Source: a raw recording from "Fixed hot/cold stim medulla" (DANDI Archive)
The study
The authors image live larval zebrafish while the water flowing past is warmed and cooled, and ask how neurons of the medulla represent hot and cold stimuli.

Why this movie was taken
It is one of many recordings in which optical planes through the hindbrain were imaged one after another, each during its own run of a similar temperature sequence; it was not chosen for what it shows. Fish 71, 6 days post fertilisation, nac -/-; Elavl3-H2B:GCaMP6s, plane index 10, aimed at the medulla; neighbouring regions may be included. The indicator sits in neuronal nuclei: each small spot is a nucleus, brighter when its neuron is active. One grey panel, 0.893 µm per pixel, 0-1068 s in 171 frames, each a 6.3 s average of 15 raw frames, so faster events are blurred. Approximate water temperature: 25 °C at first; cooling to 21.5 (45-92 s); stepwise warming to 31 (92-228 s); held near 31 to 327 s; cooling to 20 (327-513 s); warming to 25 (513-637 s) and 30 (637-697 s); held to 749 s; cooling to 25 (749-885 s) and 20 (885-981 s); warming to 26.5 (981-1033 s), then near 26. Contrast is fixed; motion and bleaching are uncorrected, the focal plane can drift, speckle is photon noise, and orientation may be rotated or mirrored.

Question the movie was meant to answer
Does the fluorescence of nuclei in this plane change with water temperature, and if so, which nuclei, where and when?

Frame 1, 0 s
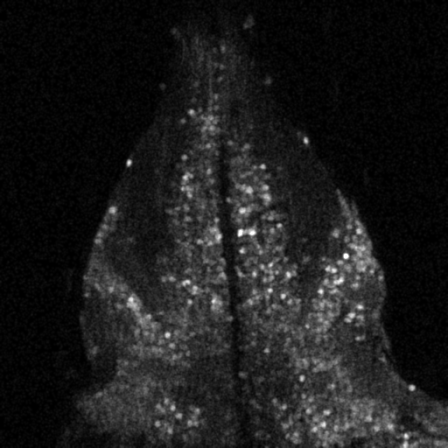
The larval hindbrain receives temperature information from the skin and turns it into changes in swimming. In larval zebrafish, trigeminal and other somatosensory neurons detect warming and cooling, and their axons reach the medulla, where second-order neurons can encode absolute temperature, its rate of change, or heat and cold separately. The tapering end is probably caudal, where the medulla narrows into spinal cord, and the broad end rostral, toward the cerebellum and midbrain. Neuronal nuclei line both sides of the dark midline in columns, with further groups along the lateral margins; the dark zones between them are probably neuropil and fibre tracts, which a nuclear indicator leaves unlabelled.

The fish is now at its 25 °C baseline, and its neurons differ widely in brightness: a few paramedian and lateral nuclei stand out among many dim ones. Because GCaMP6s brightness also depends on expression level and focus, one frame cannot separate ongoing firing from strong labelling. The lateral group is brighter and broader on one side than on the other, which a slightly tilted plane could explain. Cooling to 21.5 °C and then warming to 31 °C will test which nuclei follow temperature, and whether they respond to the change or to the level reached.

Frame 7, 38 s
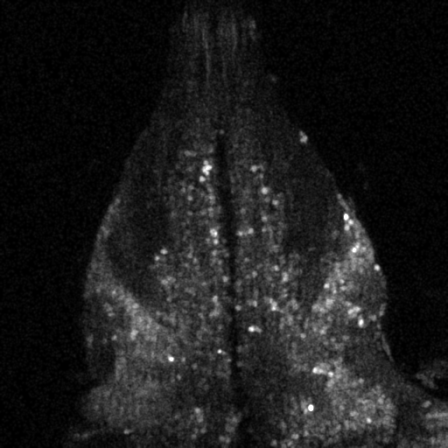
The hindbrain is still at 25 °C, so this interval shows baseline conditions rather than a response to cooling. Most of the early change is probably the plane settling to a different depth: over the first 13-19 s, nuclei vanish from the caudal taper, leaving faint lengthwise streaks, and the bright nuclei of several regions are replaced together. Real silencing would dim nuclei in place, without changing the tissue outline and neuropil borders. The 0 s nuclei are therefore a poor baseline for later comparison.

A few paramedian neurons flanking the midline, bright at 6-13 s, do weaken in place by 25 s, although the temperature is constant. Residual drift or excitation at the start of scanning could explain this, so brightness in these cells is not by itself a sign of cold.

The anatomy then holds steadier, and a few neurons probably fire spontaneously. Between 31 and 38 s, a small caudal paramedian cluster and scattered rostral nuclei brighten, while a rostral nucleus beside the midline, bright since 13 s, dims. Such opposite changes among nearby nuclei fit individual activity better than a shared shift, though slight residual drift remains possible. With cooling due at about 45 s, temperature is unlikely to be the cause; these cells show how much nuclei fluctuate without a stimulus.

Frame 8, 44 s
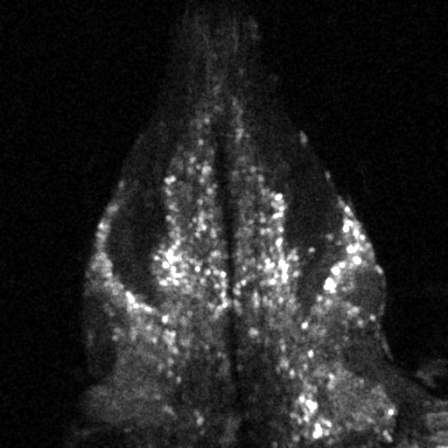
A large part of the hindbrain brightens within one frame, but the tissue in focus has probably changed too, so this cannot yet be called a cold response. Nuclei light up on both sides, along the columns bordering the neuropil, in paired mid-hindbrain clusters and along the lateral margins. Such near-symmetric brightening could be a population burst, perhaps accompanying a struggle, which would drive premotor neurons and shift the brain together.

Against activity alone, nuclei reappear toward the caudal taper where lengthwise streaks dominated, the neuropil borders sharpen, a dark oval opens within one lateral group, and several bright rostral nuclei vanish. These changes fit a depth shift with the outer outline nearly fixed, partly returning taper nuclei like those lost after 0 s.

Cooling is only just starting, so there has been little temperature change to detect. If the same nuclei dim while the anatomy stays put, activity becomes more likely; persistent brightness would favour a new plane or sustained firing.

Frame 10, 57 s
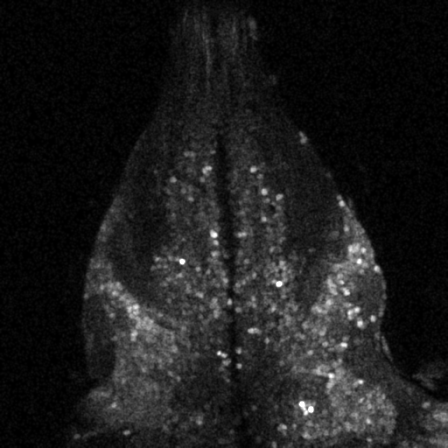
The widespread brightening ends while the water is still cooling, so these neurons are not simply tracking cold. Nuclei along the neuropil borders and in the paired mid-hindbrain clusters stay bright at 50 s, then mostly fade by 57 s. Some dim in place, including nuclei along both caudal neuropil borders, as calcium falling after a burst would predict. A brief response to cooling onset remains possible, as does activity accompanying a struggle.

Part of the fading is probably another depth shift. Nuclei leave the taper, lengthwise streaks return, and the lateral rim loses its sharp row of nuclei on one side. This partly reverses the change at 44 s, so neither a pure burst nor a lasting new plane fits.

A few neurons stand out against the decline: a nucleus beside the midline, isolated ones in the former mid-hindbrain clusters, and a small rostral midline group already visible at 50 s. They are candidates for firing during cooling, but could also have just entered focus.

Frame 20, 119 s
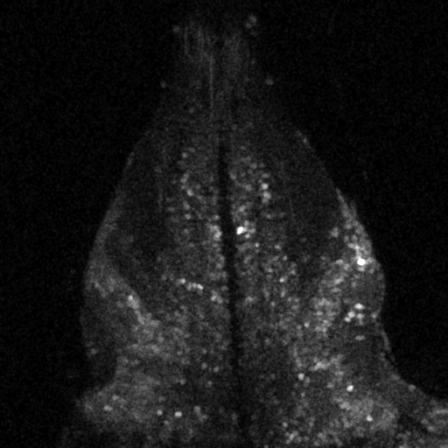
As the water cools toward 21.5 °C, a few paramedian neurons beside the midline become steadily brighter while the plane holds fairly steady, making them the first cold candidates. A pair on one side is only modest at 25-38 s, in 25 °C water, strengthens from 57 s and peaks at 88-100 s; a nucleus across the midline rises with it. Most neighbouring nuclei do not follow. These cells had not come from heat, so cold drive fits better than release from heat suppression, but they were also bright at 6-13 s without any cooling.

Other neurons do not change together. An isolated nucleus in one mid-hindbrain group stays bright through 88 s and is gone by 94 s, around the reversal from cooling to warming; one cycle cannot exclude coincidence. A neighbour is brightest around 63-75 s, and one across the midline is already declining by 75 s, so neither tracks the whole cooling ramp. A lateral-rim nucleus strengthens by 94-101 s, possibly with warming.

By 113 s, in early warming, the brain has probably moved in depth: nuclei are replaced on both sides, neuropil borders change, and a short transverse row of nuclei appears. The paramedian pair dims and its counterpart grows brighter across this shift, so that split cannot be read as opposite responses to warming.

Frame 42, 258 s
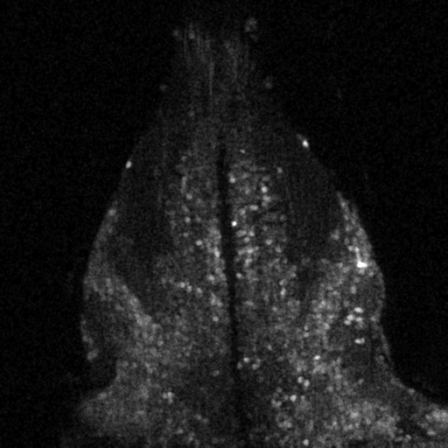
As the water warms from 24 to 31 °C, one cold candidate loses its signal while a few other neurons gain theirs, in a plane steady enough to follow both. The paramedian nucleus that had brightened with cooling stays strong at 24 °C until 144 s, drops between 144 and 163 s as warming resumes, and is weakest at 219-258 s, near 31 °C. That fits cold drive or heat suppression.

Two neighbours beside the midline do the reverse. They are dim at 113-163 s, flare at 176-182 s as the water reaches 28 °C, dip at 188 s, are brightest near 232 s, just after 31 °C is reached, and decline by 258 s while the heat is held. They could be driven by warming and then adapt.

At 176-182 s, nuclei in both medial columns, the transverse row and the neuropil borders brighten with them, and much of this subsides by 188 s, with a second, less abrupt rise at 214-232 s. Such shared flares could accompany swimming bouts, so the heat candidates may follow movement rather than temperature. The row itself weakens at 163 s, brightens in both flares and fades again, so it does not simply follow temperature. The lateral-rim nucleus and nearby cluster stay bright throughout, probably reflecting strong labelling or sustained firing. Slow drift probably adds to the changes at the rostral groups and medullary margins.

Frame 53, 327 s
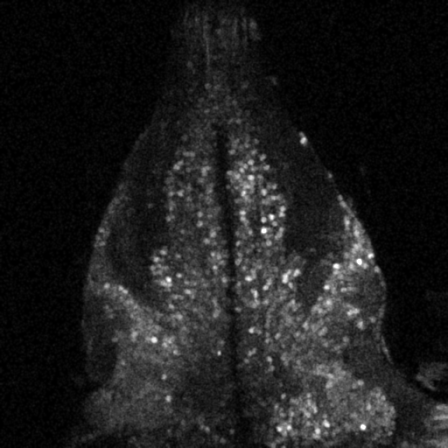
Through sustained 31 °C, a small paramedian group on one side gradually becomes more active, or better focused. Two or three neighbours beside the neuropil brighten from 270 to 302 s, dip at 314 s, and at least one is bright again at 327 s. They can be followed in place, so they are candidates for slowly building activity in heat, not for signalling warming rate. Caudal neurons across the midline flare only around 314 s, which fits a brief burst better than temperature coding.

At 327 s, as cooling begins, paired mid-hindbrain clusters and neurons bordering the neuropil stand out, much as described at the first cooling onset. A shared onset response or struggle is possible, but one cluster was already visible by 302 s. A depth shift probably contributes: the transverse row has gone, neuropil borders have sharpened and nuclei return toward the taper. Whether the clusters fade again as cooling continues will be informative.

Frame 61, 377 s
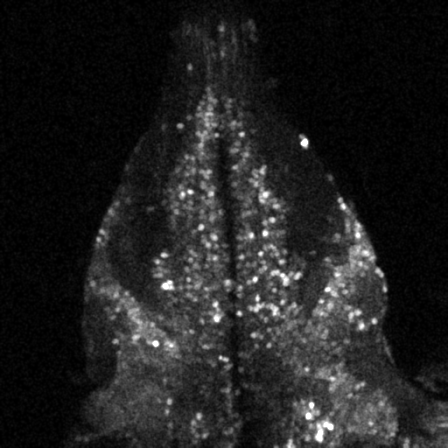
The paired mid-hindbrain clusters do fade at the second cooling onset, but then return and strengthen as the water cools to about 28 °C. They and the caudal paramedian nuclei dim together by 333 s, so the brightness at 327 s was probably a brief burst, a momentary depth shift, or both. From 339 s the clusters brighten again and stay bright through 377 s. A cooling response is possible, but the first cooling produced no such sustained rise.

One paramedian nucleus beside the neuropil follows the same dip and recovery, then stays bright, which weakens its case as a simple heat-coding cell. The lateral-rim cell also brightens in place, most clearly after 358 s.

A depth change and slow drift probably contribute: a transverse row stands out by 346-352 s, nuclei progressively fill the caudal apex, and many rostral nuclei give way to a few intense ones. Those gains therefore cannot be read as cold recruitment. Nuclei holding position as cooling approaches 20 °C will be the better test.

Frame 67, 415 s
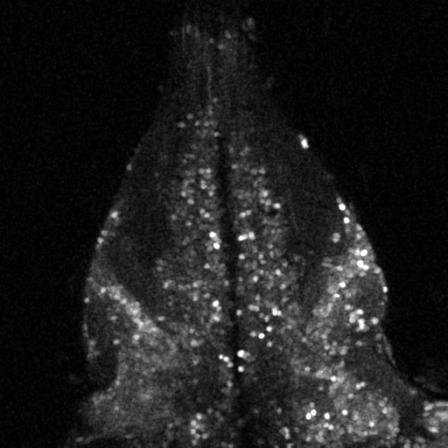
As the water cools from about 28 to 23 °C, the paired mid-hindbrain clusters lose brightness, weakening the suggestion that they respond to cooling. The cluster across the midline declines first, from about 383 s, and its partner is much reduced by 415 s.

Paramedian neurons on both sides of the midline do the opposite. One adjacent pair strengthens by 383-390 s and its counterparts by about 390-402 s; both groups remain bright at 415 s as neighbouring nuclei dim. They lie where the pair and its counterpart brightened during the first cooling, so the rise has now repeated. In the first cooling they brightened from a 25 °C baseline, so cold drive is more likely than mere release from heat suppression. Two rostral midline nuclei also stand out by 402 s, but may have entered focus.

Depth drift probably continues: taper nuclei gradually disappear, and the intense rostral group is replaced by scattered nuclei. The medial columns then dim broadly between 408 and 415 s. A further shift probably contributes, so this is not clear evidence of cold silencing, although a brief fall in population activity is possible.

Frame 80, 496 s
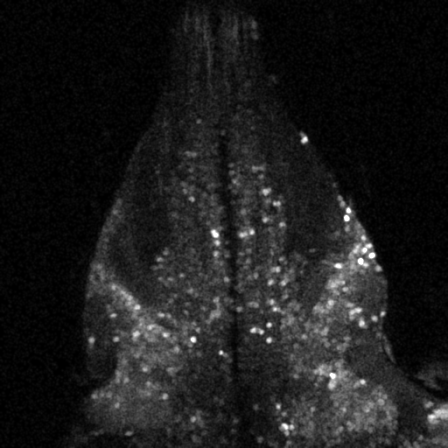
As the water cools from about 23 to 20.5 °C, most hindbrain neurons show no cold-driven rise, and many in the medial columns dim, especially on one side. Depth drift probably causes much of this: taper nuclei give way to lengthwise streaks, one lateral margin loses its row of nuclei, and new nuclei enter the opposite lateral cluster. Gradual cold silencing could add to the dimming but cannot be separated from drift here.

The paramedian pair stays bright throughout. It already sits at the top of the brightness range shown, so a further graded rise would be invisible and a plateau cannot be claimed. Its counterparts across the midline remain visible but weaken after about 433 s, although the water is still cooling; drift, adaptation or a response to falling rather than low temperature could explain that. The two rostral midline nuclei noted at 402 s fade by 452 s, so they do not track continued cooling, although a neighbour persists.

A rostral paramedian nucleus on the other side of the midline emerges by 452 s and stays bright, making it a weak cold candidate that may simply have entered focus. Warming from 513 s will test both.

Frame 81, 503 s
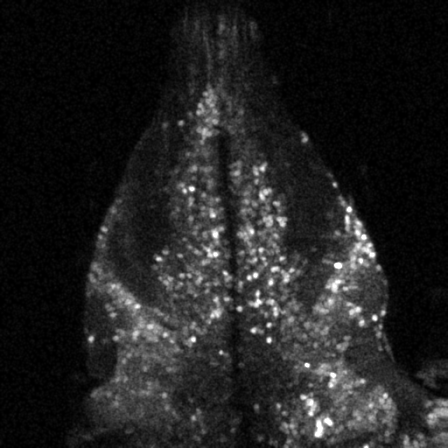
Many hindbrain neurons brighten together within one 6 s frame, while the water cools by only about 0.1 °C, to just above 20 °C. That is too abrupt to follow the smooth ramp. The medial columns fill with bright nuclei on both sides of the midline, and a rostral group brightens on one side. A population burst, perhaps with a struggle, could do this; a cold threshold is possible but unproven.

A depth shift probably contributes. A compact nuclear group appears at the caudal apex, mainly on one side, the midline gap gains a sharp caudal end, and the lateral-rim cell dims. Yet many paramedian and lateral nuclei stay in place, so any shift is small or uneven, and much of the in-place brightening may be activity.

The paramedian pair's counterparts no longer stand out as clearly. A similar jump at 44 s came as cooling was about to begin; this one comes late in the ramp, weakening an onset-response explanation.

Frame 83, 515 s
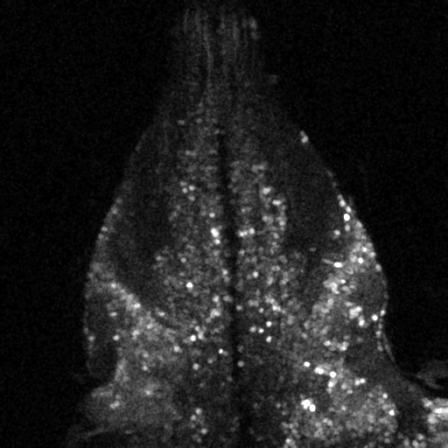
The population brightening peaks at 509 s and lasts only about two frames, so it does not represent sustained coding of 20 °C. Nuclei in both medial columns are brightest at 509 s, then dim widely by 515 s. Cooling has only just given way to warming, too small a temperature change to make heat-driven silencing likely. Calcium falling after a burst probably explains much of the dimming, since many nuclei fade in place over successive frames.

A return of the brain toward its earlier depth probably adds to it. The caudal apex group disappears and lengthwise streaks return, the midline gap loses its sharp caudal end, and the intense rostral group is largely replaced. The sequence resembles that at 44-57 s, fitting a burst with a brief movement, perhaps a struggle.

The paramedian neurons across the midline stand out again from 509 s, and the bright pair persists through 515 s. Their weaker contrast at 503 s was therefore temporary, and warming can still test them as cold candidates.

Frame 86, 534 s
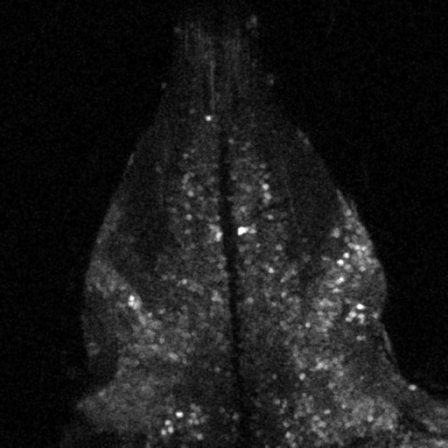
Early warming, from 20 to about 22 °C, brings no broad increase in hindbrain activity. Neurons of the medial columns and the rostral groups instead dim progressively in place from 515 to 528 s. Calcium still falling after the burst suspected at 503-509 s could contribute, as could slow drift.

The brain then shifts in depth by 534 s. An isolated medial nucleus, the rostral midline nuclei and the intense rostral cells on one side disappear together, while a different rostral cluster appears across the midline, so these losses are not evidence of silencing by warming. The plane that appears resembles that of 113-258 s, which also arrived in early warming, so the temperature stimulus itself probably moves the tissue.

The paramedian neurons flanking the midline diverge: the pair on one side stays bright through 528 s, then weakens, whereas its counterpart dips at 521 s and is brighter at 528-534 s. The same split accompanied the shift at 113 s, so focus favouring one side explains it better than opposite responses to temperature. One caudal nucleus near the midline brightens at 528 s, before the larger shift, and stays bright; it may be firing or newly in focus.

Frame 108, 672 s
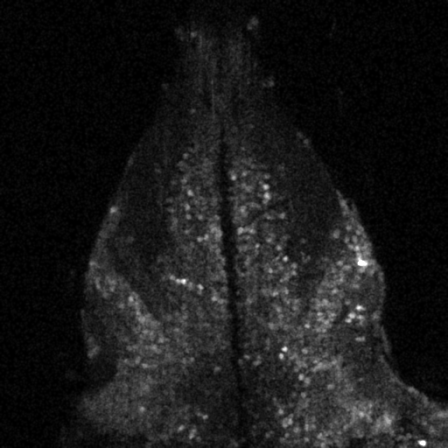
The paramedian neurons flanking the midline lose fluorescence as the water warms from about 22 to 28 °C. The brighter nucleus stays strong through 590 s, at up to 24.5 °C, and is only modest at 659-672 s, at 27-28 °C, in a similar plane. It also faded in the first warming, between 24.5 and 26 °C, so a cold or heat-suppressed response has now repeated.

Other neurons differ: an isolated medial nucleus on that side is bright at 578-603 s but not at 647 s, so it does not simply follow warming. Two neighbours beside the midline, which flared on the way to 31 °C in the first warming, brighten again at 659 s near 27 °C, strengthening their case as heat candidates.

From 609 to 640 s many nuclei are replaced, although the water is steady near 25 °C; the earlier anatomy largely returns by 647 s. That is a depth shift, not a response to 25 °C, and it dims the brighter nucleus for its duration.

Between 647 and 672 s, while warming is faster, the transverse row and a lateral-rim cell brighten sharply. The row also stood out late in the first warming, making it a possible warming-responsive group, but refocusing could explain both.

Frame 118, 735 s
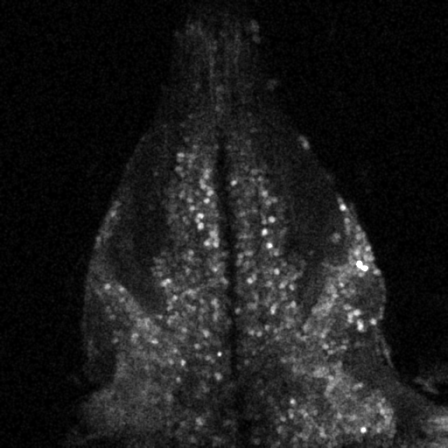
Neurons in one caudal medial column become more active, or better focused, as the water reaches 30 °C. They brighten by 704 s and many remain brighter at 716-722 s, when much of the surrounding anatomy again resembles 685 s. The two heat candidates beside the midline are bright again too, most strongly at 709 s, as they were near 28-31 °C in the first warming. Heat-driven firing is therefore plausible, though one nucleus flaring at 722 s fits a brief burst better.

The transverse row weakens by 691 s while warming continues, partly recovers at 697-716 s, fades again at 722 s and is gone at 735 s. This further weakens its case as a warming-responsive group.

By 735 s, different sharp, bright nuclei fill both medial columns and the rostral hindbrain. The temperature is steady, so a response to changing temperature is unlikely. A depth shift probably explains most of this: neuropil borders change, the rostral midline gap closes in, the midline heat candidates vanish, and the overall rise in brightness is much smaller than in the jumps at 44 and 503 s. The bright lateral-rim cell and nearby cluster persist, so they do not report this change.

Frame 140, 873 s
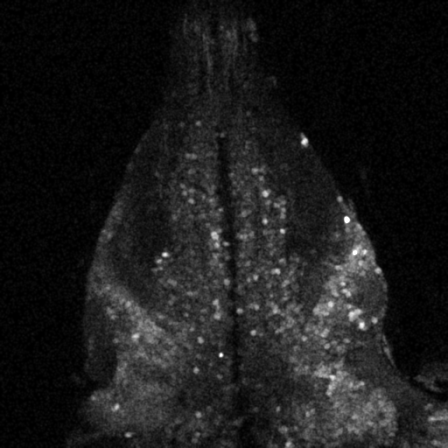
The plane that appeared at 735 s largely persists, but neurons of one caudal medial column are dimmer by 747-760 s, around the start of cooling. That fits a small burst ending or further drift.

As the water cools from about 28 to 25.5 °C, many medial neurons become more active or better focused. Paired mid-hindbrain clusters and a rostral midline group are bright at 804-848 s, then fade by 873 s, near 25 °C. The second cooling showed a similar rise and fall at about 30-25 °C, which reopens the possibility of a transient response to falling temperature. However, nuclei again fill the caudal apex by 848 s and then vanish, so temperature-linked tissue movement could bring the same cells into focus each time.

A paramedian group beside the midline stays moderately bright in place at 873 s while its neighbours dim, and further cooling to 20 °C will test it as a cold candidate. An isolated cell at the caudal lateral margin brightens by 779 s and persists, but it was also bright at 264-283 s in steady 31 °C water and absent in the planes seen during warming, so it probably reports focus.

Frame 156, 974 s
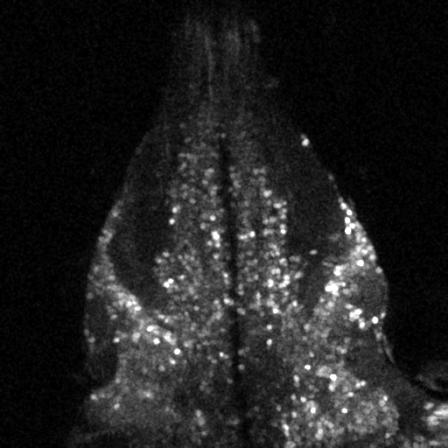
Paramedian neurons on both sides of the midline become more active as the water cools from about 25 to 20.5 °C. The group already moderately bright at 873 s strengthens by 942-955 s, and the nuclei across the midline brighten from 892-905 s; both stay bright at 974 s. They occupy the positions that brightened in the first and second coolings, and the plane closely matches the one in which they were modest at 25 °C, so a third repeat makes them strong cold candidates. The isolated caudal-margin cell shows no rise with this cooling, so it does not track it.

Between 955 and 974 s, near 20.5 °C, mid-hindbrain clusters, neuropil-border nuclei and both lateral margins brighten widely. The jump at 503 s came at nearly the same temperature, which makes a cold threshold, perhaps triggering a struggle, more plausible, although the similar jump at 44 s, near 25 °C, argues against cold alone. Sharper lateral rows and some replaced rostral nuclei suggest a small depth shift, but most nuclei, including the paramedian cells, hold position, so most of the gain is probably activity. One mid-hindbrain cluster was already brightening by 942 s.

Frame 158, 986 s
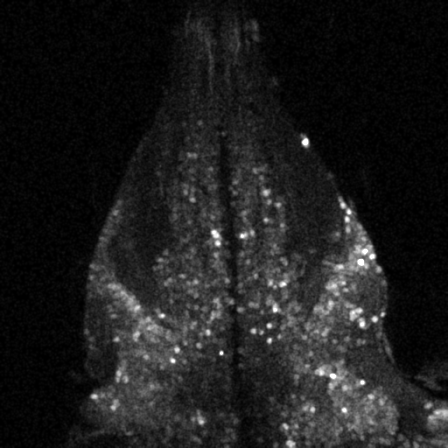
The widespread brightening ends within about 12 s, as cooling bottoms out near 20 °C and warming has barely begun. Heat-driven silencing is therefore unlikely. Nuclei along the neuropil borders, in the mid-hindbrain clusters and in the lateral groups are already dimmer at 980 s, with much of the anatomy unchanged, and fade further by 986 s. This stepwise decline in place fits nuclear calcium clearing after a population burst, perhaps from a struggle, better than it fits sustained coding of cold. As at 503-515 s, the burst ended around the coldest point.

A depth shift probably adds to the loss by 986 s: a bright rostral lateral nucleus vanishes, while small nuclei beside the rostral midline sharpen or appear.

The paramedian group stays bright as its neighbours dim, so its signal is not just part of the burst. Across the midline, one nucleus stays bright while its neighbour weakens at 986 s. Further warming will test whether these cold candidates fade as they did after 534 s.

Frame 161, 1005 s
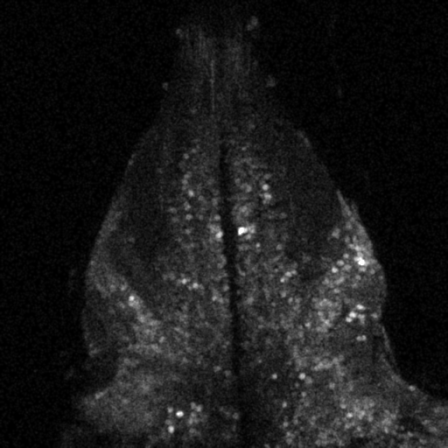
Early warming, from about 20.5 to 23.5 °C, coincides with a depth shift that splits the cold candidates instead of silencing them together. The paramedian group stays bright at 993 s, then weakens at 999 s and is modest by 1005 s. The nucleus across the midline instead brightens at 999 s and stays bright. The same split came with the same change of plane at 113 s and 534 s, both also in early warming, so it is best explained by tissue moving a little differently in depth on the two sides. It does not show that one side is suppressed while the other responds to warming.

The shift falls mostly between 993 and 999 s. The caudal lateral margin loses its row of nuclei, isolated rostral nuclei disappear, and a rostral cluster emerges on one side. The broad dimming is therefore not clear heat-driven silencing. The isolated caudal-margin cell fades by 993-999 s and is gone by 1005 s; having shown no rise with cooling, it left focus.

A short transverse row also appears at 999 s. It stands out mainly in the plane that arrives with warming, so refocusing explains its timing at least as well as activity.

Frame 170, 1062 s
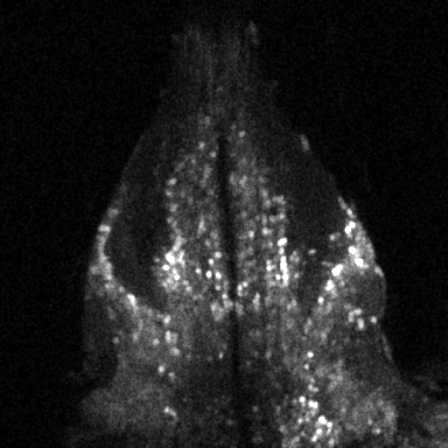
The last cold candidate to stay bright also loses its signal as the water warms past about 25.5 °C. The nucleus beside the midline is bright at 1005-1018 s, dims in place by 1024-1030 s and stays modest through 1055 s, near 26 °C. The plane holds through this fall, and in the first warming the same nucleus dropped between 24.5 and 26 °C, so cold-driven activity or suppression by warming fits well. The transverse row weakens by 1018 s while warming continues, so it still does not track temperature.

At 1062 s, neurons of the mid-hindbrain clusters, medial columns and both lateral margins brighten within one frame, although the water has only eased from 26.5 to about 25.7 °C over the previous half minute. Cold cannot be the only trigger of such jumps. The pattern closely repeats that of 44 s, also near 25-26 °C, suggesting that one set of neurons is recruited as a unit. A population burst with a struggle would fit, since nuclei are drawn out along the body axis in this frame, as if the tissue moved during it. A depth shift surely contributes: neuropil borders sharpen, one rostral cluster vanishes and a denser one appears across the midline, while a lateral group persists.

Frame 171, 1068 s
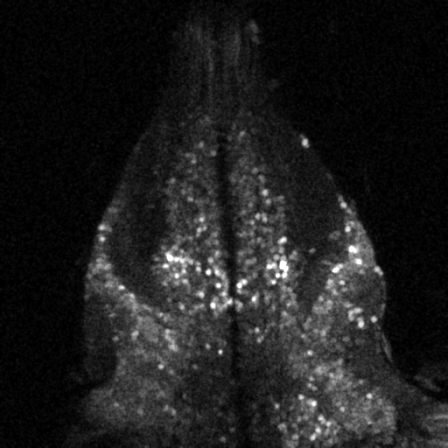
The widespread brightening at 1062 s already breaks up by 1068 s, with the water still near 26 °C, so these neurons are again not following temperature. Nuclei along both caudal neuropil borders fade, and both lateral margins dim, as calcium clearing after a burst might produce. The cores of the mid-hindbrain clusters stay bright, while neurons flanking the rostral end of the medial columns stand out beside the midline; these could be firing later or longer than the rest. The frame resembles 50 s, so the burst unfolds much as the first one did.

A depth shift probably contributes much of the change: small nuclei replace others in both columns, lengthwise streaks sharpen in the taper, and a caudal-margin cell becomes compact and bright, fitting a return to focus.

The recording ends with the paramedian neurons, which strengthened in all three coolings and lost signal on rewarming, as the best cold or heat-suppressed candidates. The population jumps came twice near 20 °C and twice at 25-26 °C, so cold may favour them but is not required.

